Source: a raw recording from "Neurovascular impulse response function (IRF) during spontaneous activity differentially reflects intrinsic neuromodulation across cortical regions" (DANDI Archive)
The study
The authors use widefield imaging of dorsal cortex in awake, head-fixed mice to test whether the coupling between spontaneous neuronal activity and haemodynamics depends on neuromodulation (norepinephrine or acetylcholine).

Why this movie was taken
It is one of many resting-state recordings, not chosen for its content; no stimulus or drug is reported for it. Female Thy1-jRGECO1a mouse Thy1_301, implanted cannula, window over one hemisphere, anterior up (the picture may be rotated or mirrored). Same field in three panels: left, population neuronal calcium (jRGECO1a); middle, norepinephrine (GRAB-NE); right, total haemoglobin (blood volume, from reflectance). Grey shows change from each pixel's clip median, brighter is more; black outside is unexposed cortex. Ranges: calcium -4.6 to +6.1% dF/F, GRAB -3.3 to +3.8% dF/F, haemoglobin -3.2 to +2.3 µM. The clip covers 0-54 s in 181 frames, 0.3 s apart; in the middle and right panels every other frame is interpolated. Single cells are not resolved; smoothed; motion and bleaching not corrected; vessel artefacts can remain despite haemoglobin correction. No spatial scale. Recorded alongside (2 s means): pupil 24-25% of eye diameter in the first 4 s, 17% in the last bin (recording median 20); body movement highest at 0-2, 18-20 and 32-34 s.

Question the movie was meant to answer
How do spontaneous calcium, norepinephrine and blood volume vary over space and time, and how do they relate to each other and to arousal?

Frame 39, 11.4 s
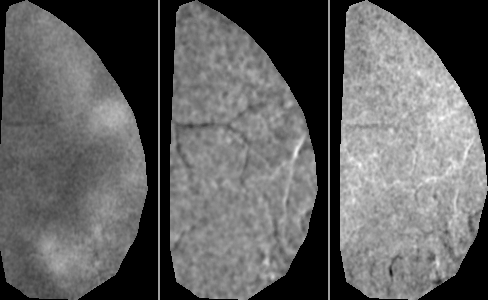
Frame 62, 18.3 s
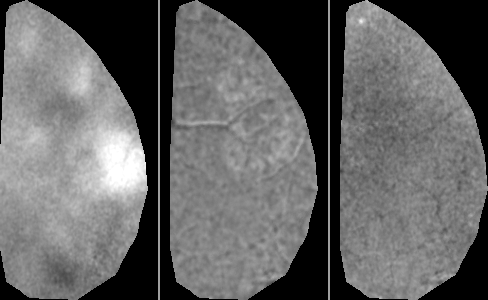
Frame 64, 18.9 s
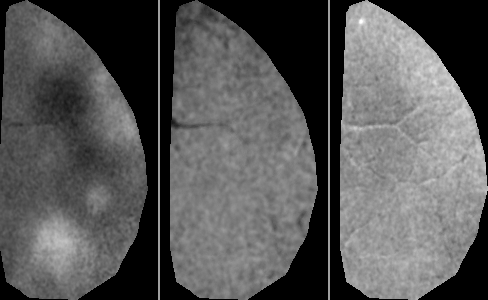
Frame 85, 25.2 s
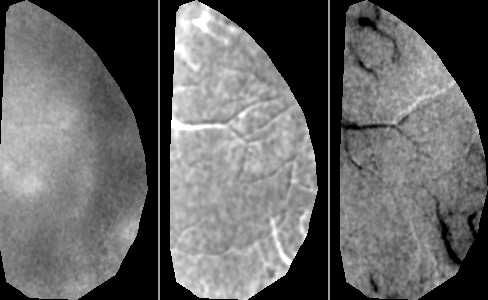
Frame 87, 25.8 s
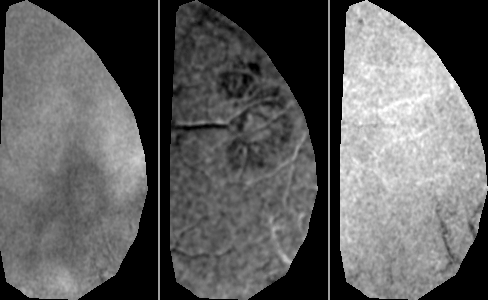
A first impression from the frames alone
A rim population fires around a silent lateral core. The calcium frames repeatedly show the same geometry: an active curved strip around a rounded lateral territory below its median at about 6.0 and 30.6 s, a strip outlasting the core at 46.8 s, and a compact part igniting beside a quiet core at 54.0 s. The notes treat this as a separate body-surface area. Another reading (inference) is a core-and-belt arrangement, in which tissue such as dysgranular or secondary somatosensory-related zones alternates with the primary core. Known from other work: these zones receive different thalamic inputs from the core, so they could leave or enter active states on different schedules.

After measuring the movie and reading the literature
Strip beside touch cortex usually quiets with it
In a few frames a patch or strip of mouse cortex is bright beside a darker patch of probable touch cortex, but in the three recordings of this mouse that combination was never more common than chance and usually rarer, so there is no rim population that fires around a silent core.

Two tests the idea most needs could not be run or went against it: there is no sensory or atlas map of this mouse, and the core-silence test found no rim.

The first reader saw an active strip wrapped around a silent lateral field and proposed that a belt of dysgranular or secondary somatosensory cortex alternates with a primary core. In four of four quoted frames there is indeed brighter tissue medial to a darker patch. They are not one structure: a compact spot at 6.0 and 54.0 s, a more anterior blob at 30.6 s, and a thin strip further medial at 46.8 s. Discs covering the lateral field were clearly low in one of the four; at 6.0 and 30.6 s they sat at their median around a small dark centre, and at 54.0 s only the posterior one was low. The 46.8 s strip is the last 0.3 s frame of a large event.

With four rim places, four core placements and three clips of this mouse, rim activity during core silence exceeded chance in 0 of 48 combinations and fell below it in 38. Averages on core silence show suppression fading with distance, while an inserted synthetic rim was detected. Spot and core correlate at 0.66 and 0.73 with zero lag, ordinary for that distance. Two other mice, with six seeds, show the same suppression. The spot preceded 1 of 28 core ignitions here and 1 of 27 in the second rest movie.

Some results go the other way. The core was low at 8 of 37 and 4 of 30 spot ignitions. The thin strip is only weakly tied to the core and, under noradrenergic blockade, not at all (r -0.06 to 0.17). That suggests separate timing, not alternation. Similar strip frames exist in the second movie, one of them only at its median.

Excerpting and display matter: 54 s clips, every third 10 Hz frame, and subtraction of each clip's median can make brief decays look like isolated strips and dim zones look silent; scattered light could hide a very narrow rim.

My reading, inferred and limited to these clips, is ordinary modular activity: neighbouring modules that usually fire together and sometimes separately. Components recover a medial module in three of three clips of this mouse, and the core itself splits in two. Published work already describes such domains (PMC10174627) and limb and whisker motifs (PMC7026117). Which body part is involved is untested. The source paper could not be read; its record mentions nothing of the kind.

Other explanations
1. Core-and-belt alternation (dysgranular or S2-related zone). Needs an excess of rim activity in core silence (came out against: 0 of 48), a fixed outline (against) and sensory or atlas mapping (cannot be run). For: single frames 25, 35, 84, 132 here and 2, 85 in rec_16137796; strip timing unrelated to the core under blockade, which the first reader listed as refuting. S2 lies lateral to S1, not medial (established anatomy). About 5%.
2. Rim leads the core. For: frames 21-22. Against: rim above 1 SD one frame before 1 of 28 core ignitions here and 1 of 27 in rec_16137796; mean rim z before ignition -0.44 and -0.53. Leads under 0.3 s are invisible. About 5% as a rule.
3. Display: clip-median subtraction and a shared signal holding 46% of variance make zones look silent or lit. Explains rec_16137796 frame 51, not the raw positive spots. A contributor.
4. Motion, vessels, haemoglobin residue. Thin vessel lines are visible but separate from the broad patches; no duplicated frames, about 0.1% of pixels at white. Motion was not measured. About 5%.
5. Scatter and out-of-focus light could raise near-core correlation and hide a very narrow rim. Not measurable without a scale; the positive control does not address it.

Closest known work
Nearest, PMC10174627 (opened, passages): ICA of mouse widefield calcium gives about 115 functional domains per hemisphere, with somatosensory core, barrel and secondary domains and movement-dependent correlations. Same: neighbouring somatosensory domains with distinct time courses. Differs: longer, finer recordings; no core-silence trigger. Left as new here: nothing beyond a negative test of rim-core alternation in short clips.
PMC7026117 (opened, passages): spontaneous forelimb, hindlimb and whisker motifs matched to evoked templates, including quiet wakefulness. Differs: voltage dye, sensory maps in each mouse.
PMC5174115 (opened, passages): review of spontaneous activity reflecting somatosensory networks; sleep, anaesthesia, development.
PMC9243138 (opened, passages): dysgranular zone and barrel field respond differently to noxious and tactile input; supports the premise of a distinct zone, not alternation.
PMC7179949 (opening only): LocaNMF regional demixing.
PMC3928052 (not in the open collection): spontaneous motifs defined by axonal projections; title only, from a check.

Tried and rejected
Could not be run: atlas registration or sensory mapping (no scale, landmarks or stimuli), full-rate timing, scatter estimate.
Core-silence maps, raw and global-removed, with halves and shift null: no rim.
Co-occurrence counts: 0 of 48 above chance, 38 of 48 below. The first count, 1 frame here, depended on ROI placement: 4 when the spot ROI was moved and shrunk, 5-9 with single smaller cores, so I do not rest on it. For the frame-181 spot, 13 of 60 and 13 of 57 (null 18.2, 17.3) are not significantly below chance, and the strip is not in 3 of 4 placements here.
Gaussian expectation from the measured correlation: 3.5 and 2.3 against 1 and 2 seen, so the low counts are mostly the positive correlation restated, not extra avoidance.
Outline and template tests, distance matching, ignition lead: no rim.
Other mice: medial-sector probability in core silence 0.000-0.035 at 14-34 px against null 0.21-0.30, six seeds; near values are partly trivial because neighbours correlate.

